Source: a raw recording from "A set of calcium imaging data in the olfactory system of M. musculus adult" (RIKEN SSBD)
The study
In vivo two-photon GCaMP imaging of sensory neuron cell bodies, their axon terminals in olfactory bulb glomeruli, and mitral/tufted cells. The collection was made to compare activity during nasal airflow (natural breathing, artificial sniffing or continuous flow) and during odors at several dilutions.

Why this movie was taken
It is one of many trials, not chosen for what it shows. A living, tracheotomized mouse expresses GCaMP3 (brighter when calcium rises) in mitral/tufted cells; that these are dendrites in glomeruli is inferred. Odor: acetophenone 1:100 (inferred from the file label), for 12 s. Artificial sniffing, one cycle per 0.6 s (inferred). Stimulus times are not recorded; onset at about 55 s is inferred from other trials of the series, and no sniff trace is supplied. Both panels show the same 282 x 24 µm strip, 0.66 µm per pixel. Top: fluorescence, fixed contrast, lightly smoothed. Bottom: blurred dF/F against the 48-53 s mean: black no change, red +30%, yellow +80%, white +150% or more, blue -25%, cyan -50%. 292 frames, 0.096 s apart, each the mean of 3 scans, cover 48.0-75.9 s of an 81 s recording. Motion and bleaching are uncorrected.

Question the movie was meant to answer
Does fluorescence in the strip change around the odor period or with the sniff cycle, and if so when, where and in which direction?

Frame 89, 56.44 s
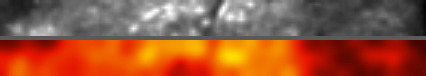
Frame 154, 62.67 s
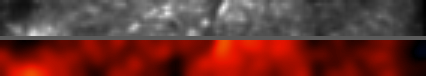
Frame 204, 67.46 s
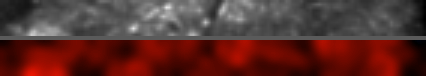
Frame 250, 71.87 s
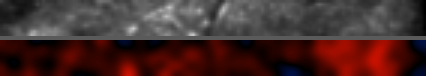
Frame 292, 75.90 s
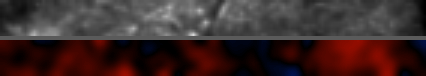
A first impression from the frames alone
A weakly odor-responsive patch becomes most active after its neighbours stop, and holds for at least 8 s. Frames: this patch is only about 10% above baseline late in the response. It is already rising at 67.08 s, before the domain reaches rest. It is about 20-25% up from 67.85 to 69.48 s and still clearly raised at 72.64, 74.27 and 75.04 s, while near-side tufts and the domain sit at or below baseline. Its near edge stays fixed and sharp. The earlier summary says three repeat trials show the same step. Known: mitral/tufted off responses in glomeruli other than those excited during odor have been reported (PMC13066794). Inference: release from lateral inhibition driven by the strongly active neighbour. The long plateau may instead need persistent firing or slow calcium. The rise beginning slightly before the neighbours end suggests it may track the neighbour's decline rather than valve closure. Slow focal drift is the main rival, since the whole trial is uncorrected for motion.

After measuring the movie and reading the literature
One bulb patch brightens when the odor ends
In four of four repeat trials at one spot in what appears to be one mouse, a small patch of the olfactory bulb brightened around the time its neighbours' odor response ended and stayed bright to the end of each clip, about 8 seconds; the cause is untested.

The tests that would settle this could not be run: there is no blank-air trial, static reference dye, dilution series or valve record. What follows rests on one patch, in one field, in four trials.

The olfactory bulb is tiled by glomeruli, where mitral and tufted cells receive input from one receptor type. In this strip, acetophenone strongly excites a middle territory and, more briefly, the near-side tissue. The claim is that a third territory beyond a sharp border becomes most active once the others stop.

The event is there in four of four trials. The patch ends at 32-50% above its pre-odor level and stays raised for about 8 s, until the clip ends, while its neighbours are mostly near baseline. At odor end, all 32 comparison windows elsewhere fell and all eight main patch windows rose. Average midpoints are 67.56 s for the patch and 67.67 s for the domain, which the fit errors do not separate.

The first description needs correction. The raw patch also responds at odor onset, by 46-62%, and exceeds that peak afterwards in only one trial. Late in the odor it is about 20% up, not 10%, and in two trials the further rise is small. Some of the odor-period signal may be light from the domain; removing the largest plausible share leaves mostly the offset plateau. The early start is seen only in the main trial.

Slow focal drift is real and similar in every trial, so it counts against the neural reading. But most of it precedes the step, the domain drifts as much and returns near baseline, and the drift fit predicts a rise of 0.04-0.18 where 0.31-0.46 is seen. Averaging and smoothing of the raw scans could blur the step but not create it. Changed sniffing is unlikely, since sniff-locked signals nearby match those before odor.

The best reading is an offset response in mitral/tufted dendrites. Its cause is untested. Release from inhibition is plausible and has been proposed for similar patterns. That the adjacent domain supplies the inhibition is not supported: in trial 18 the patch peaks while the domain is still raised, and afterwards the two fluctuate together in three of four trials. A sensitive glomerulus recovering as odor clears remains possible, though the patch lags at onset.

The nearest paper opened, PMC13066794, already reports glomerular offset patterns in mitral/tufted dendrites, with acetophenone among its odors. What remains new is small: one example under apparently constant artificial sniffing, with a plateau weakly tied to the sniff in three of four trials.

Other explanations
1. Sensitive glomerulus suppressed at high concentration and recovering as residual acetophenone clears (about 20%, overlaps with inhibition). For: sensitive mitral/tufted glomeruli are often non-monotonic (PMC11908152). Against: the patch does not lead at onset but lags the domain by about 0.1-0.2 s (frames are 0.096 s), and post-odor sniff locking is weak in 3 of 4 trials (0.016-0.043; 0.078 in trial 18). Test: dilution series, not available.

2. Cortical feedback or intrinsic persistent firing (about 15%). For: long plateau, weakly sniff-locked in 3 of 4. Against: trial 18 is sniff-locked; slow GCaMP3 may hide locking. Untested.

3. Odor-locked focal shift (about 12%). For: slow stereotyped texture drift in 4 of 4, and shifts to 0.5 µm. Against: drift mostly precedes the step, the domain drifts as much without staying bright, and the drift fit predicts 0.04-0.18 against 0.31-0.46 seen. That fit assumes brightness is linear in texture change. Needs a red reference.

4. Airflow or valve change at odor end (about 8%). Against: sniff-locked amplitude elsewhere resembles its pre-odor value. Needs blank-air trials.

5. Bleed-through, bleaching or processing (under 3%). Domain light falls as the patch rises, and bleaching would dim it. Averaging 3 scans, smoothing and fixed contrast blur edges and timing by about 0.1 s but cannot create an 8 s rise limited to one side.

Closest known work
NEAREST: PMC13066794 (opened). Same: mouse mitral/tufted glomerular dendrites, two-photon, acetophenone in the odor set, anticorrelated ON and OFF glomerular patterns, odor information lasting 10 s or more; release of inhibition proposed. Differs: awake mice with passive odor presentation, 5 s odor, GCaMP6f, population statistics. Left as new: one patch under inferred artificial sniffing after 12 s odor.

PMC4219419 (opened at the passage). Same: mitral cells occasionally show off-responses. Differs: single cells; rare in glomerular-layer interneurons.

PMC3578271 (opened). Same: offset responses in the glomerular layer, tested with odor duration. Differs: juxtaglomerular neurons, transient.

PMC6397952 (opened). Same: mitral/tufted responses to concentration decrements. Differs: spikes, single-sniff scale.

PMC11908152 (opened). Same: suppression of sensitive glomeruli at high concentration. Differs: passages returned describe no offset responses.

PMC3610170 (opened). Warns that sniff bursts can mimic offset responses in awake mice.

PMC8059884 (opened). Suppressive calcium responses nearly always come with glutamate suppression, a caution against assuming lateral inhibition.

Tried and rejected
- Neighbour-specific release: average timing agrees, but single-trial order varies and trial 18 goes against it.
- Fixed slow rhythm in the plateau: cross-trial correlations -0.17 to 0.80.
- Earliest-onset (high-affinity) signature: absent.
- Drift as the full cause: predicts too small a rise.
- Step anywhere in the strip: 0 of 32 placebo windows rose.
- Detector offset: subtraction raises all patch values, pattern unchanged.
- My first report gave a 0.6-pixel maximum shift from a cut-off printout; it is 0.75.
- Trial 19: not in the list.

